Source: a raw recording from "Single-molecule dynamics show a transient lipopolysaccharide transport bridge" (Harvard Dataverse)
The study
The authors film bacteria (inferred to be live Escherichia coli) with one subunit of the machine, LptA, B, C, D or E, dye-labelled. By general knowledge, these proteins carry LPS from the inner to the outer membrane. The collection compares subunits and, in other files, arabinose induction of LptC variants or LpxC inhibition, with controls. Fast recordings are for tracking, slower ones for spot lifetimes.

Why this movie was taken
It is one of several tracking recordings of labelled LptC, the inner-membrane-anchored subunit, in untreated cells. Yellow to white is LptC (tag and exact dye unknown) in TIRF, which lights only the side of each cell next to the coverslip. Blue is cell bodies from one inverted phase-contrast still taken about 73 s earlier and repeated in every frame; it cannot show change and may be offset. There are 150 frames, 0.10 s apart, 0 to 15.2 s, from the start of a 51 s recording. The field is a spot-rich 30.7 µm crop, 0.080 µm per pixel, smoothed, background-subtracted, with fixed contrast and no bleach or drift correction. Spots can vanish by bleaching, blinking or leaving the lit zone; some may be dye on the glass. No stimulus is recorded.

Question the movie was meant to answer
How do individual LptC spots behave over time in untreated cells: do they move or stay in place, and how long does each remain visible?

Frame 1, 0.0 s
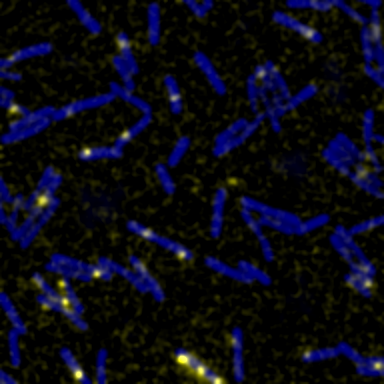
These rod-shaped bacteria, inferred to be live E. coli, build LPS at the inner membrane and must move it across the aqueous periplasm to the outer leaflet of the outer membrane. From other work, the ABC transporter LptB2FG uses ATP to extract LPS and pass it to LptC, which is anchored by a single transmembrane helix. LptC hands it to periplasmic LptA, which can bridge to LptD/E in the outer membrane. LptC could therefore behave in at least two ways: drifting through the fluid inner membrane alone or with the transporter, or being held nearly still when the bridge ties it to the slow-moving outer membrane. Following single spots over time is meant to separate these.

At the start, detectable LptC is sparse. Many cells show none, while others carry one to three discrete foci, both mid-body and near poles, so no single preferred site is evident. Only a few molecules are probably labelled or within the TIRF zone. One cell is exceptional, with three bright foci joined by fainter signal along its length, perhaps from more labelled LptC or blurred mobile molecules. A weak spot beyond any cell outline may be dye on glass. One frame cannot reveal mobility or lifetime.

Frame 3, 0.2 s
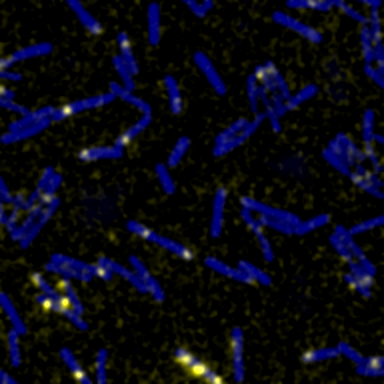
LptC already looks mixed in its mobility. In the long isolated cell, one focus holds its place while its neighbour holds for 0.1 s and then shifts about 0.3 µm toward the pole. In other work, a single-helix model protein diffuses in this membrane at about 0.4 µm²/s and TatA at about 0.13 µm²/s (PMC4276291), which would carry a molecule roughly 0.15-0.3 µm along the cell in 0.1 s, so this step fits free drift, or a different molecule appearing there. The steady focus could be LptC held in a bridge, but two intervals are too few to tell.

Other molecules appear or vanish. The focus near one pole of an upper-right cell weakens and is lost within 0.2 s, and the bright one in a packed clump dims as it shifts about 0.4 µm, whereas a chained cell gains a sharp focus and two foci brighten in the crowded cell group. Bleaching, blinking, leaving the TIRF zone, or motion blur could each explain the losses. The weak off-cell spot also faded, which does not rule out blinking dye stuck to the glass.

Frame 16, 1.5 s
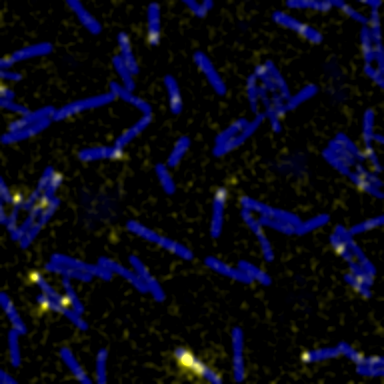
A held population of LptC is now becoming clearer. In the long isolated cell, the steady focus stayed within about 0.05 µm for 1.1 s, then looked slightly smeared at 1.3 s and was gone by 1.4-1.5 s. Free drift at 0.1 µm²/s would spread a molecule roughly 0.5 µm along the cell in that time, so this LptC was probably held, as a bridge to the outer membrane would do. Its loss could be release into fast drift, bleaching or blinking. In the small crowded group of touching cells that brightened earlier, now with three foci, two also stay in place throughout, one of them within 0.1 µm, while LptC at that group's outer pole shifts inward and is back at the tip by 1.5 s, suggesting a mobile molecule or exchange.

In the brightest cell, signal gathers from three foci into one dominant focus nearer one pole, with a dimmer neighbour, too crowded to trace individuals.

A weak off-cell spot keeps recurring at one place, as blinking dye stuck to the glass would.

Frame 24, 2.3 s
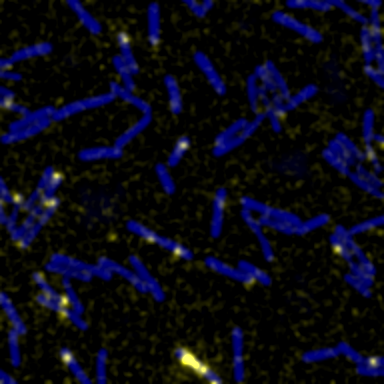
The held and mobile behaviours of LptC are separating further. In the small three-focus group, one of the two steady foci still keeps its place at 2.3 s: it has been visible in every frame since the start and has stayed within 0.1 µm, whereas free drift at 0.1 µm²/s would spread a molecule about 0.7 µm in that time. This LptC is therefore probably anchored, with the Lpt bridge the likeliest tether. Its steady partner fades from 2.1 s and is lost by 2.2-2.3 s, and another focus appears almost 1 µm from the survivor by 2.3 s, so a relocated molecule and a new one both remain possible.

A short cell shows the opposite behaviour: LptC lights up near mid-body by 1.9 s and reaches the nearby pole by 2.3 s, about 0.7 µm away, as expected for drift in the inner membrane.

In the long isolated cell, a focus near one pole shows at 1.6 s, vanishes by 1.9 s and returns within roughly 0.3 µm by 2.2 s. Blinking or a second molecule could explain this, so disappearance alone cannot be read as release from a bridge.

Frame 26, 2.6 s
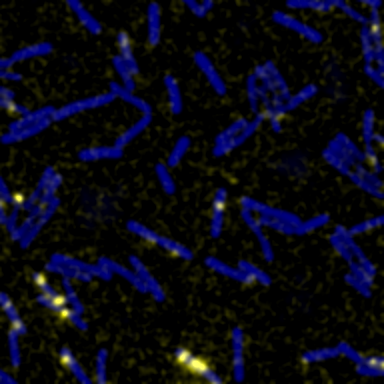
LptC that had been held since the start is lost in a single step. In the small three-focus group, the focus that kept its place for 2.3 s goes from full brightness to nothing at 2.4 s with no movement beforehand, as bleaching or blinking of a held molecule would look, though release into fast drift cannot be excluded. Visible lifetime is therefore not binding lifetime. The focus that lit up almost 1 µm away at 2.3 s stays in place and has brightened strongly, and by 2.6 s another appears about 0.5 µm from the lost one. That could be the same LptC after a dark or blurred frame, or a second molecule. A polar focus in a cell below also barely moves; this fits tethering, though 0.2 s is too short to exclude slow drift.

The LptC that reached the short cell's pole is nearly gone by 2.4 s, through bleaching, blinking or perhaps following the curved pole out of the TIRF zone. Both foci in the long isolated cell dim nearly in place by 2.6 s, whereas the brightest cell redistributes its signal between frames, consistent with several mobile molecules.

The recurring off-cell spot flares at 2.4 s and is much weaker by 2.6 s, as blinking dye on the glass would, so single-frame appearances over cells need caution.

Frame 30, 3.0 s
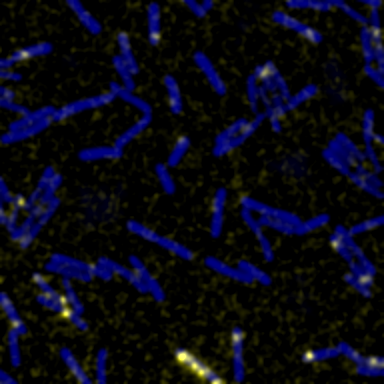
LptC again splits within one group of touching cells. In the small three-focus group, the lower focus holds its place for the whole 0.4 s, where free drift at 0.1 µm²/s would spread a molecule about 0.3 µm. Together with its earlier steadiness, this favours a tether such as the Lpt bridge. Its neighbour smears at 2.7 s and is gone by 2.8 s, yet at 3.0 s a focus lights within about 0.2 µm of the site whose long-held LptC vanished at 2.4 s, so that molecule may have blinked or the site may have been refilled. LptC at the outer pole elongates inward and fades, as expected if molecules start to move before being lost from view.

The polar LptC in the cell below creeps about 0.5 µm inward by 2.8 s and then is lost, so my suggestion that it was tethered now looks wrong.

Elsewhere, a short cell's focus stays put until 2.8 s, blurs and vanishes, perhaps released. Chained-cell LptC brightens at a pole without leaving it, though the pole itself limits movement. In the brightest cell, two foci spread into a string, fitting several mobile molecules.

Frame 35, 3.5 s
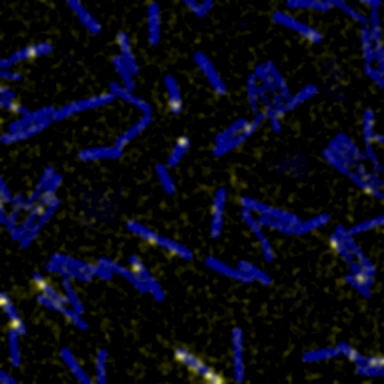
Some LptC now seems to switch from drifting to holding, as capture into a transport bridge would predict. In an upper-left cell, a focus moves about 0.5 µm along the cell by 3.2 s, then stays put through 3.5 s. In the three-focus group, LptC near the outer pole brightens, shifts inward by roughly 0.6 µm until 3.3 s, then stops. Replacement by a second molecule could mimic both, and 0.2-0.3 s of stillness is weak evidence for binding.

Stronger for tethering, the lower focus in the two-focus cell beside this group keeps its place for all 0.5 s, although the nearby pole may also confine it. New LptC foci in a short cell and the long isolated cell appear by 3.2 s and likewise hardly move.

The previously steady lower focus in the three-focus group drops sharply at 3.1 s. Weaker signal returns within 0.3 µm, then is gone by 3.5 s, so blinking, exchange or release remain unresolved.

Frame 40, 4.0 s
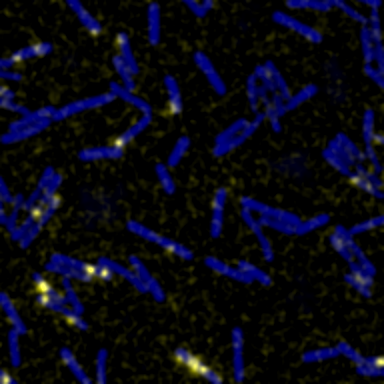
LptC now gives a clear case of a molecule that goes dark without moving away. In the three-focus group, a focus near the inner end is visible at 3.6-3.7 s, lost at 3.8 s, and back at 3.9-4.0 s within about 0.1 µm. A tethered LptC whose dye blinks fits this best, though a second molecule at the same site could mimic it. By contrast, LptC near this group's outer pole splits into two foci, smears at 3.9 s and separates again, as mobile molecules would.

In the packed clump, two foci gain signal and mostly keep their places, but one shifts about 0.4 µm by 4.0 s. The two-focus cell dims sharply by 3.6 s and then loses both foci; neighbours brighten meanwhile, arguing against a field-wide focus change.

In the long isolated cell, signal changes site by about 2 µm in 0.1 s, too far for drift, so different molecules are likely. The upper-left focus I suggested was captured creeps on toward the pole, weakening that idea.

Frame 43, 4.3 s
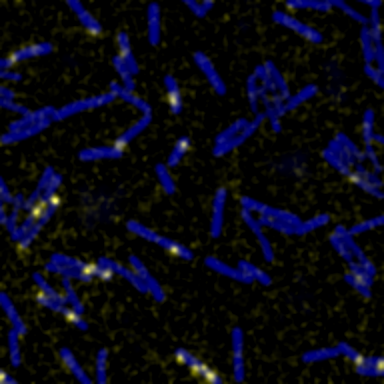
LptC shows its two behaviours side by side in the three-focus group. The focus that went dark and returned near the inner end stays within roughly 0.3 µm through 4.3 s and brightens at 4.2 s. This modestly supports a held molecule with a blinking dye, though slow drift or exchange is still possible. At the outer pole, two foci merge into a smear at 4.1 s, leaving one weakening spot, as expected if mobile molecules bleach or leave the lit zone.

In the long isolated cell, LptC creeps about 0.3 µm toward the pole in 0.3 s, about what free drift at 0.1 µm²/s predicts, so nothing there requires a tether. The brightest cell's central cluster spreads into separate foci by 4.3 s, again fitting several moving molecules.

Just above the three-focus group, one LptC focus holds until 4.2 s, then looks double, while its partner fades and partly recovers nearby. Fading alone therefore still cannot time release from a bridge.

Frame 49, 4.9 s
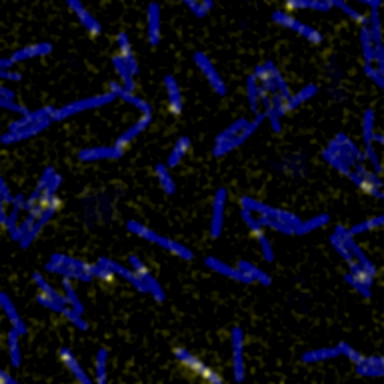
Some LptC molecules go dark where they stand, which fits a held molecule whose dye blinks or bleaches. In the cells just above the three-focus group, the main focus stays within about 0.1 µm from 4.3 to 4.7 s, where free drift at 0.1 µm²/s would spread a molecule about 0.3 µm, then drops sharply at 4.8 s. Its partner dims and re-brightens at nearly the same site, 1.8 µm away, too far for LptC to have drifted from the main focus in 0.1 s.

LptC in the long isolated cell stops creeping and fades in place by 4.9 s, and one focus in the packed clump holds similarly until 4.7 s. A bridge could explain each, but so could brief slow drift.

In the three-focus group, LptC near the outer pole brightens at 4.5-4.6 s, then smears poleward and fades, probably mobile. The inner-end focus creeps about 0.4 µm before disappearing, so my case that it was held is now weaker.

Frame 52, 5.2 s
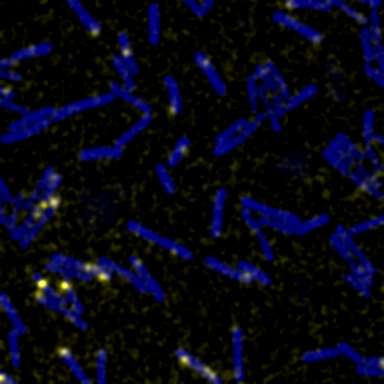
LptC becomes visible again in the three-focus group, in the molecule-by-molecule way expected of blinking dyes or entry into the lit zone. A bright, compact focus near one outer pole appears within 0.1 s at 5.1 s and holds its place at 5.2 s, while a second, about 1.8 µm away at a neighbouring cell's pole, brightens sharply at 5.2 s. A weak focus persists beside the first, so that LptC did not simply drift there. Sharpness hints at slow molecules, but 0.1 s cannot show binding.

Just above, LptC shows both behaviours. The focus that probably dropped out at 4.8 s is strong again at 5.2 s at nearly the same site, so that loss was more likely a dark spell than bleaching or release. Its partner creeps about 0.5 µm toward it, weakening the case that the partner was held. LptC in an adjacent cell moves about 0.7 µm poleward and fades, fitting membrane drift.

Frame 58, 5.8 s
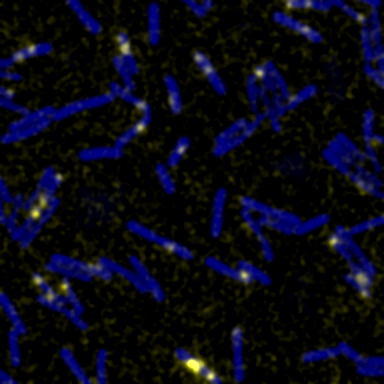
LptC now gathers and holds in the brightest cell. Its focus strengthens and shifts about 0.7 µm inward from 5.2 to 5.5 s, then stays within roughly 0.1 µm through 5.8 s. The strong rise suggests several labelled LptC overlap there, perhaps in neighbouring transporters, but 0.3 s of stillness cannot prove a bridge.

In the three-focus group, LptC at a neighbouring cell's pole fades by 5.3-5.5 s and recovers at nearly the same site by 5.6 s, consistent with a blinking held molecule or replacement. LptC at the outer pole settles from 5.4 s, though the cell end may confine it. Another focus near the inner end lasts only 5.5-5.6 s, hardly moving before it vanishes.

Just above, two foci smear together at 5.4 s; one compact focus returns briefly, then only diffuse signal remains, as mobile LptC would give. The long isolated cell's focus brightens at 5.4 s and stays within 0.3 µm, which free drift alone could explain.

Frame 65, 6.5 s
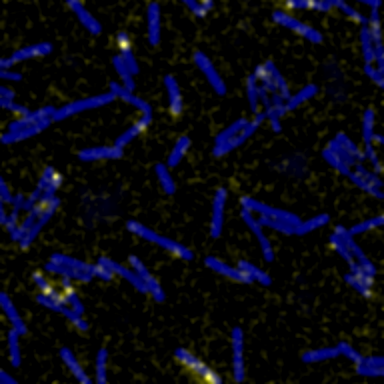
LptC stays visible for longer in the three-focus group, where molecules mostly hold or creep. The focus at a neighbouring cell's pole barely moves until 6.0 s, shifts about 0.6 µm by 6.3 s, then settles. Free drift at 0.1 µm²/s gives a similar total, so this may be slow drift between pauses. Beside it, LptC shifts about 0.5 µm by 6.2 s, then stays within about 0.2 µm to 6.5 s, while a third focus appears at 6.2-6.3 s and smears by 6.5 s. Better evidence for holding comes from the packed clump's outer pole, where LptC stays within about 0.2 µm throughout, although the cell end may confine it.

LptC just above the group flares at 6.0 s, drops sharply, and is gone by 6.4 s. The long isolated cell's focus fades nearly in place at 6.3 s, leaving release and bleaching unresolved.

In the brightest cell, the gathered signal spreads and weakens, with one focus left nearer the end that runs out of the field by 6.5 s; the earlier cluster was probably a transient overlap of mobile molecules, not a lasting assembly.

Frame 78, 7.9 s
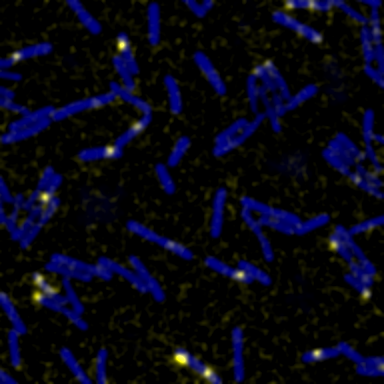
LptC now gives its clearest sign that holding and blinking coexist. In the packed clump of aligned cells above the three-focus group, two LptC sites about 1.3 µm apart alternate: one dominates at 7.1 s, the other at 7.4 s, both shine at 7.7 s, and the first alone at 7.9 s, back within about 0.1 µm. Their joint appearance argues against one molecule hopping, so two LptC with blinking dyes are likely, the first probably held, though replacement at fixed sites is possible.

Near the pole of an upper-left cell, LptC keeps within about 0.2 µm for all 1.4 s, where drift at 0.1 µm²/s would spread it about 0.5 µm. This supports a tether such as the bridge. A chained-cell focus instead creeps about 0.4 µm from 6.7 to 7.6 s, goes dark for one frame at 7.7 s and is lit again at 7.8 s about 0.3 µm further on, as slow drift with a blink would look, or another molecule.

In the brightest cell, signal gathers mid-cell at 7.1 s, then favours the one pole inside the field from 7.4 s, fitting mobile or blinking molecules.

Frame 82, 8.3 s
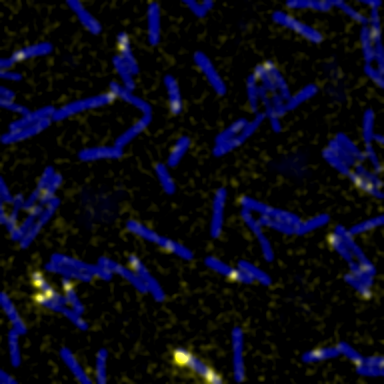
LptC now gathers and mostly holds in the three-focus group. Three compact foci near the adjoining cell ends sharpen by 8.0 s. The one at the outer pole stays within about 0.15 µm until 8.3 s, while the other two blur together at 8.1-8.2 s and then resolve again, having shifted no more than about 0.3 µm. All three could be LptC tethered in bridges, but free drift at 0.1 µm²/s would give about the same spread, and the poles confine movement. A focus at an adjacent cell's tip appears only at 8.3 s.

Near the pole of the upper-left cell, LptC holds until 8.2 s, extending its long stay, then dims and splits toward the tip: release, or a second molecule. LptC in the aligned clump drops sharply at 8.0 s without visible travel, again resembling a dark dye. One chained-cell focus smears at 8.1 s before disappearing, more like release. In the brightest cell, the polar focus now persists throughout, probably several overlapping LptC molecules.

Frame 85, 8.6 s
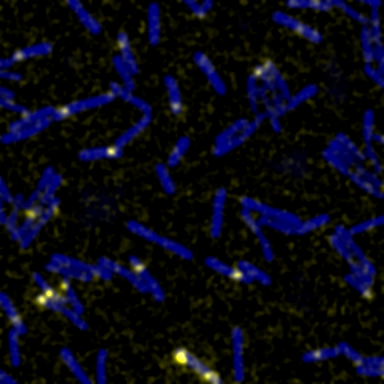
LptC in the three-focus group now separates by fate more than by movement. The outer-pole focus, steady until 8.3 s, weakens at 8.4 s and is gone at 8.5 s with no visible trail, more like bleaching or blinking than a slow walk away, though release into fast drift could also blur it out. Of the two LptC that blurred together earlier, the inner one now keeps its place within about 0.1 µm and its partner within about 0.2 µm. Free drift at 0.1 µm²/s would spread a molecule about 0.25 µm in that time, so a bridge is plausible, mainly for the inner one, but not shown.

In the aligned clump above, two LptC foci about 1.9 µm apart shine together at 8.4 s, then swap dominance by 8.5 s, again favouring separate molecules over one that hops. LptC in a chained cell appears at 8.5 s and brightens in place. By contrast, one near the pole of a cell beside the group smears, then ends about 0.5 µm inward, consistent with membrane drift.

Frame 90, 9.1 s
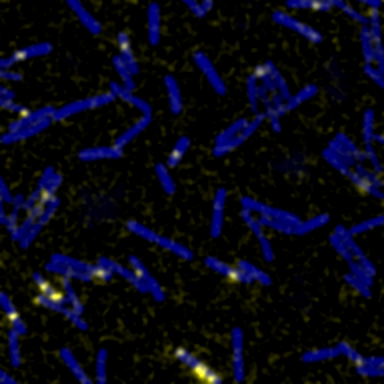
LptC that looked held in the three-focus group now divides into one molecule that moves and one that goes dark and returns. The middle focus creeps about 0.7 µm along its cell toward the outer end, at or above the 0.3-0.5 µm expected over 0.5 s at 0.1-0.2 µm²/s, so my suggestion of a bridge there is weakened. Its outward neighbour drops out at 8.9 s but is recovering by 9.1 s within about 0.3 µm of its earlier place, more like a blinking or replaced molecule than a lost one. A focus appearing beside them at 8.8 s stays within about 0.2 µm and brightens, though 0.3 s is brief.

In the brightest cell, the polar LptC cluster that had lasted over a second collapses between 8.9 and 9.1 s while signal rises about 2 µm away. That is too far for a molecule to drift so quickly, so bleaching or dispersal plus other molecules becoming visible is likelier.

LptC in a touching pair of cells nearly disappears at 8.8-8.9 s, then returns within about 0.2 µm, suggesting a held blinking molecule or replacement. The bright chained-cell focus instead fades in place by 8.8 s, leaving bleaching and release unresolved.

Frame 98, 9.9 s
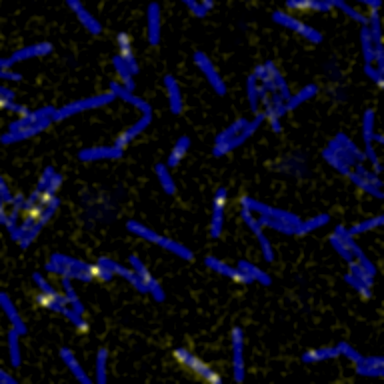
LptC shows in the three-focus group why one lost spot is not one lost molecule. Its middle focus keeps roughly its place to 9.4 s, though it looks double at 9.3-9.4 s, goes dark at 9.5 s and returns within about 0.1 µm at 9.6 s before fading again, as a held molecule with a blinking dye would, though replacement by a close neighbour could mimic this. LptC at the neighbouring outer pole brightens by 9.4 s, holds through 9.6 s, then shifts about 0.3 µm. Another appears at the group's far tip at 9.5 s and barely moves, but the pole may confine it.

Just above, LptC creeps about 0.8 µm and fades, while a second focus emerges 1.5 µm away at 9.6 s and brightens. The two briefly coexist, so the bright focus at 9.9 s is probably a different molecule, not a long-lived bridge.

In the brightest cell, signal spreads from one end and weakens by 9.9 s, fitting mobile molecules plus bleaching or blinking.

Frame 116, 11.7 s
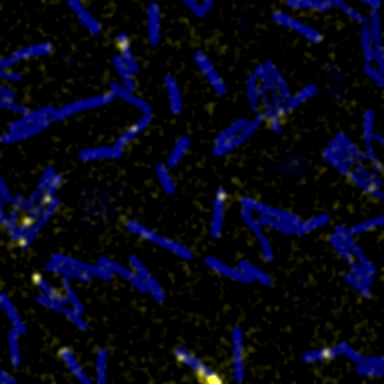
LptC gives a strong hold in a touching pair of short cells: one focus stays within about 0.1 µm for 0.9 s, where free drift at 0.1 µm²/s would spread it about 0.4 µm. A bridge to the outer membrane is the likeliest cause. From 10.9 to 11.4 s signal is brighter and about 0.5 µm away, but at 11.5-11.6 s a focus is back at the first site before it is lost by 11.7 s, so a second molecule passing or overlapping explains this better than simple release. In the packed clump, LptC holds one site within about 0.2 µm from 10.8 s on, joined at 11.2 s by a steady focus at the lower pole.

In the three-focus group, an LptC that appears by 10.4 s holds within about 0.2 µm until 11.1 s. A weaker focus then lies nearer the tip, and a bright one at the tip by 11.7 s, as a molecule let go from a tether would give, though replacement is possible. Its neighbour at the outer pole disappears in place by 11.4 s.

Chained-cell LptC instead creeps about 0.6 µm from 10.5 to 11.1 s, fitting drift.

In the brightest cell, intense signal near the end that leaves the field appears by 10.2 s, nearly drops out at 11.1-11.2 s and is back by 11.7 s, so its weakening at 9.9 s was not mainly bleaching; several LptC probably overlap there.

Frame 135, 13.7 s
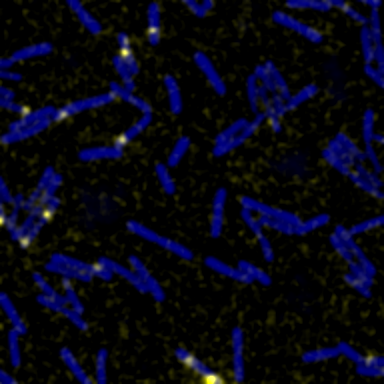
LptC now shows its longest hold, in the packed clump of aligned cells. The focus at the clump's lower pole is visible in every frame from 11.7 to 13.7 s and stays within about 0.2 µm until 13.3 s, where free drift at 0.1 µm²/s would spread it more than 0.5 µm; it then shifts about 0.4 µm and is nearly back by 13.7 s. A bridge to the outer membrane is a likely tether, although the cell end may confine it and replacement could mimic it. Two other LptC in the clump fade at 12.4-12.6 s, one after holding its site within 0.2 µm until 12.2 s, while another appears about 1 µm away at 13.0 s.

In the three-focus group, the tip LptC moves about 0.8 µm inward by 11.9 s, is back and bright at the tip by 12.5 s and is lost within one frame at 12.6 s, so if it was released earlier, it remained mobile. A second focus creeps about 0.5 µm, then vanishes by 13.4 s.

Chained-cell LptC shifts about 0.6 µm at 13.3 s, goes dark for 0.3 s and is lit again at 13.7 s within about 0.1 µm, fitting a mobile molecule that stops and blinks, or replacement. The brightest cell's signal near the field edge persists, dimming and recovering, probably through overlapping molecules.

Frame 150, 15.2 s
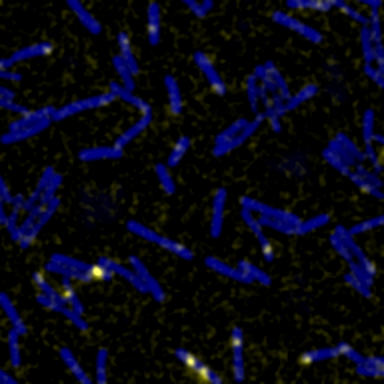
LptC ends this stretch with a strong hold where touching cells meet end to end, near the long isolated cell. A focus there nearly vanishes at 13.9-14.0 s, brightens by 14.2 s, then stays within about 0.3 µm to 15.2 s, where drift at 0.1 µm²/s would spread it about 0.45 µm. A bridge is plausible, but its rise in brightness suggests a second labelled LptC overlapping, and cell ends confine movement.

The lower-pole LptC of the packed clump lasts until 14.5 s, extending its unbroken stay since 11.2 s to about 3.3 s, apart from the brief shift of about 0.4 µm. A last focus 0.4 µm away at 14.6 s is gone by 14.8 s, so release, bleaching and replacement remain unresolved.

A chained cell gives the clearest hold followed by movement: LptC keeps within about 0.2 µm until 14.2 s, then can be followed frame by frame about 0.8 µm along the cell to its junction by 14.7 s, and disappears. Its continuous path favours release into drift, though replacement is not excluded.

The brightest cell's signal near the field edge spreads into a string of foci, then two away from that end, so the apparent gathering was transient, as overlapping mobile LptC would be.

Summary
From other work, LptC sits in the inner membrane, takes LPS from the ATP-driven transporter LptB2FG and passes it to an LptA bridge leading to LptD/E in the outer membrane. LptC should drift when free (a model single-helix protein diffuses there at about 0.4 µm²/s, PMC4276291) and hardly move when bridged.

Sparse labelled LptC formed foci at mid-cell and poles at 0.0 s. Some drifted about 0.7 µm within 0.4 s (short cell, 1.9-2.3 s). Others held: within 0.1 µm in every frame for 2.3 s in the small three-focus group (0.0-2.3 s), about 0.2 µm for 2.2 s near an upper-left cell's pole (6.1-8.3 s), about 0.1 µm for 0.9 s in a touching pair (9.9-10.8 s), and, in the packed clump, about 0.2 µm for 1.4 s (10.8-12.2 s) and mostly 0.2 µm for 3.3 s at the lower pole (11.2-14.5 s, with one brief shift of about 0.4 µm). Several went dark and returned at almost the same place (3.6-4.0, 7.1-7.9 and 9.4-9.6 s), as blinking held molecules would. Some apparent holds later crept, so I withdrew those cases. The brightest cell kept regrouping, as overlapping mobile molecules would, rather than a stable assembly.

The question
Largely answered in kind, only roughly in proportion. LptC both moves and stays in place. Movement is clearest at 1.9-2.3 s and 8.6-9.1 s; holding is clearest at 0.0-2.3, 6.1-8.3 and 11.2-13.3 s. Among linked track segments of eight detections (about 0.8 s), outside the brightest cell, about a sixth spread less than 0.08 µm r.m.s., as in a replicate LptC recording; simulated free drift at 0.05-0.1 µm²/s gives under a twentieth. Periplasmic LptA, judged the same way, gives about four fifths, although some of those may be dye on glass. Most trackable LptC therefore wanders and a minority is held. Linking favours slow molecules, so the mobile share is probably underestimated. One focus held and then moved about 0.8 µm along its cell in consecutive frames (14.2-14.7 s), the best candidate for release.

Visible lifetimes ran from one or two frames (0.1-0.2 s, the majority) to more than 2 s, the longest well-localised stay being about 3.3 s. These are not binding times: bleaching, blinking, exit from the TIRF zone and replacement all end or extend a spot, and the best hold was lost in a single frame at 2.4 s without moving first. Detected foci also fell by about 30% over 15 s, consistent with bleaching. The bridge is unlabelled, so tethering is inferred; control strains are needed.

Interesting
1. LptC foci recur at particular sites. One upper-left cell's pole has a focus within about 0.3 µm in roughly 70% of frames, and the end-to-end contact near the long isolated cell is lit at 0.0, again near 9.9 s and at 14.2-15.2 s. Transport sites may be reused, or pole confinement, chance and crowding may suffice. Low confidence. Compare recurrence with randomised positions, alongside labelled LptD and a division marker.

2. One cell carries far more signal than its neighbours throughout. It could contain more LptC, or be damaged or more permeable to dye. Confident it differs, unsure why. Measure total LptC per cell with a saturating label and a viability stain.

3. Many cells dark at 0.0 s gain foci later, such as those at 5.2 s, while others lose theirs. Dark-state recovery, entry into the TIRF zone or diffusing molecules becoming bound, and therefore sharp, could cause this. Moderately confident in the turnover, not its cause. Repeat in fixed cells to isolate blinking, and disrupt the bridge to see whether sharp arrivals fall.

